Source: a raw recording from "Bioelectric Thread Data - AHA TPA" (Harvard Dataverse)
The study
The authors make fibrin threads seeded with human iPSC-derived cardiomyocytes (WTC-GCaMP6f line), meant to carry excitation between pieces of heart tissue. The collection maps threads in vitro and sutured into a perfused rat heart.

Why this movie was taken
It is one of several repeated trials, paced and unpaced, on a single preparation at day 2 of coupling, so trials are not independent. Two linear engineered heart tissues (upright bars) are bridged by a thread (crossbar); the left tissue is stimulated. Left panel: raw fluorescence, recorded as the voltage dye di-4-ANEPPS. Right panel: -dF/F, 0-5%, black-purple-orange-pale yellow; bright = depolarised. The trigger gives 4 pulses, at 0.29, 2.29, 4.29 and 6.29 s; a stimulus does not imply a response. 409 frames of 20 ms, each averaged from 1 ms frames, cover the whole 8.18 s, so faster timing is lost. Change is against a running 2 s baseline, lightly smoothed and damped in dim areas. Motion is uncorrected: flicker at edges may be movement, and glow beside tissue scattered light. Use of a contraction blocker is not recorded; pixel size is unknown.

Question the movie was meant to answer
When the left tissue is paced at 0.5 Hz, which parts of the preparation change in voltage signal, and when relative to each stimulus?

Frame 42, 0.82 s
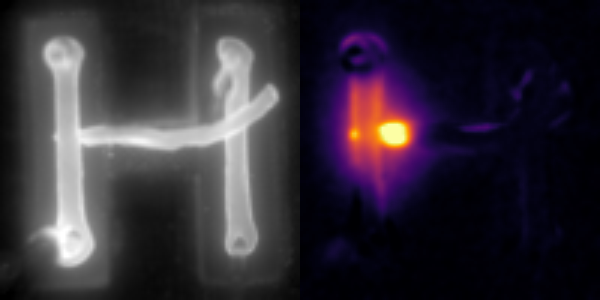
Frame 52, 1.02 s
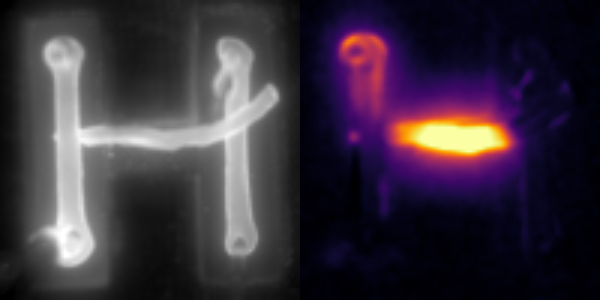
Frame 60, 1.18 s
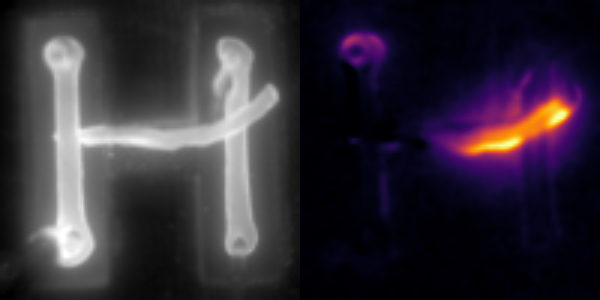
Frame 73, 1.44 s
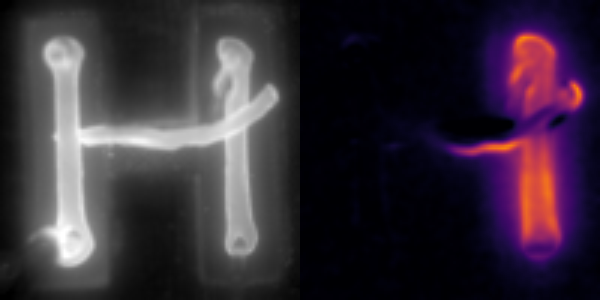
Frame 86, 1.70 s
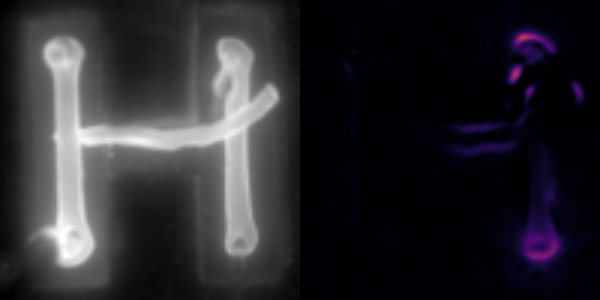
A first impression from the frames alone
The large-to-small contact seems slower than the small-to-large contact. Seen: at 0.68, 2.73 and 4.67 s the left muscle at the contact is depolarised while the thread base is not. The base then fires abruptly (2.79, 6.78 s). The notes estimate about 80-110 ms at this contact and about 60 ms at the second, where a thin thread excites a whole bar. Established: source-sink reasoning predicts the opposite, with a large muscle driving a thin strand easily and a thin strand struggling to drive a large muscle. Inference: load alone does not explain the delays. The left contact may have few gap junctions or a layer of poorly excitable cells or bare fibrin, while the long overlap at the right lets many thread cells inject current together. The result matters for thread design because overlap length may count for more than mass mismatch.

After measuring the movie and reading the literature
Slow contact swaps when the paced side swaps
A wait of about a tenth of a second before heart muscle fires an attached heart-cell thread is real, but pacing from the other side moved the longer wait to the other contact in 4 of 4 usable beats of one recording, so it is not explained by one badly joined contact.

A cultured thread of human heart cells bridges two bars of engineered muscle. The first reader saw the left bar wait before firing the thread, judged the right hand-over quicker, and suspected a poor left junction or short overlap.

The tests that would prove the cause (varied overlap, junction staining, 1 ms maps) cannot be run here. The one decisive test available, pacing the other side, came out against a purely local cause.

The wait is real: 4 of 4 beats here and 15 of 15 in paced trials 036, 038 and 041. The wave passes along the left bar without stopping, and the thread fires later at the bar's edge, leaving a double upstroke. The lag is about 100-130 ms at 0.5 Hz here and about 185 ms at 1 Hz. Left exceeds right in 19 of 19 forward paced beats if the right thread is timed mid-crossing, but in 15 of 19 if timed at first contact.

In 052 the other tissue was paced and the wave ran backwards. Now the right contact was slower than the left in 4 of 4 usable beats. A fifth beat was dropped because the left bar had already fired from its own end. At the left contact, leaving the thread took 37-74 ms (lower limb) or 70-112 ms (upper), against 103-152 ms entering it; a second estimator and fits far from the thread agree. So long and short contacts changed places, contradicting left junction quality or overlap as sole causes.

The right contact alone does not prove a direction effect. Entering took 82-116 ms (lower) or 135-174 ms (upper), leaving 63-104 ms at 0.5 Hz, but at matched short intervals the lower limb shows no extra delay on entry (87-116 against 107-134 ms).

Cause is untested. The free thread's upstroke is faster and its signal larger than in the bars, so it may be a stronger source; a side branch met by a passing wave may also be harder to enter than a bar met head-on. Dye, depth and averaging could create part of the contrast. Simple size mismatch does not fit: widths are similar, and Purkinje-muscle junctions have the opposite sign (PMC12089142).

Could processing produce this? Twenty-millisecond averaging and 8-bit display blur timing, but the no-contact null stays within about 10 ms. Landmark choice, hidden muscle and scattered light can change the forward left-right difference; they are less able to shorten the left delay by half in reverse. All this is one preparation and one reverse trial, with irregular capture. The record reports propagation only.

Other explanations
1. Poor coupling or bare fibrin at the left. For: long, rate-dependent delay there. Against: much shorter in reverse, 4 of 4 usable beats, although thread conduction was no faster in 052. Poor coupling may add to a direction effect. Sole main cause about 15%.
2. Long overlap speeds the right contact. Against: in reverse that contact was the slower one, 4 of 4; the left overlap may span the bar too. Overlap was never varied: untested. About 10%.
3. Geometry: a wave passing a side branch (entry) versus a wave arriving along the thread (exit). Fits the same data as source strength; not separable. About 25%.
4. Landmark or optical artefact. For: right delay 116 to -23 ms by landmark; first-contact landmark removes the left excess in 4 of 19 beats; hidden muscle; scattered thread light. Against: left double upstroke; far-from-contact fits still give 50-73 ms in reverse. My direct scatter test was confounded by bar repolarisation and does not settle this. About 20% for the forward left-right difference.
5. Size mismatch alone. Predicts slow exit from a thin thread; left shows the opposite, 4 of 4. About 5%.
6. Run-down or irregular capture in 052. Could lengthen right reverse delays; hard to make left ones shorter. Cannot be excluded with one reverse trial.

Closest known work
Nearest opened: PMC12089142 (passages). Purkinje-muscle junctions, model set after Tan et al. 1989: muscle to strand about 1-3 ms, strand to muscle 5-8 ms. Same: delay at a strand-muscle junction depends on direction. Differs: opposite sign at our left contact, engineered tissue, far longer delays. What is left as new: a forward/reverse comparison on one engineered thread bridge.
PMC10154624 (opened, passages): rabbit AV node and Purkinje optical mapping; double upstrokes with di-4-ANEPPS mark step delays (3-8 ms at Purkinje junctions), and the atrium-to-node delay grows with rate. No direction test in passages read.
PMC12477673 (opened, passages): implanted hiPSC-CM tissue, coupling delay 89 ± 50 ms by calcium; one direction.
PMC9007348 (opened, passages): patch-host model; no junction delay in passages read.
PMC6004416 (search opening only): fibrin microthread contraction; no bridge seen there.
PMC2711367 could not be opened.

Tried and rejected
Display-panel timing: saturates at 5% on the thread. Single steepest upstroke at contact pixels: jumps between bar and thread components. First windows for 041 and 052: wrong beats or failed fits, redone in checks. Reverse beat at 5.84 s, left contact: excluded, because the upper end in the rotated view (lower left bar in the original view) was already active before the thread arrived, so that bar was not driven by the thread alone; my first draft wrongly kept its upper-limb value and guessed at scatter. Scatter test: confounded by repolarisation. Half-amplitude estimator: lowers right into-thread values from 100-116 to 82-97 ms (lower limb); reported. No 1 ms data, no varied overlap, no staining: those tests cannot be run. Movies 034 and 039 not opened.

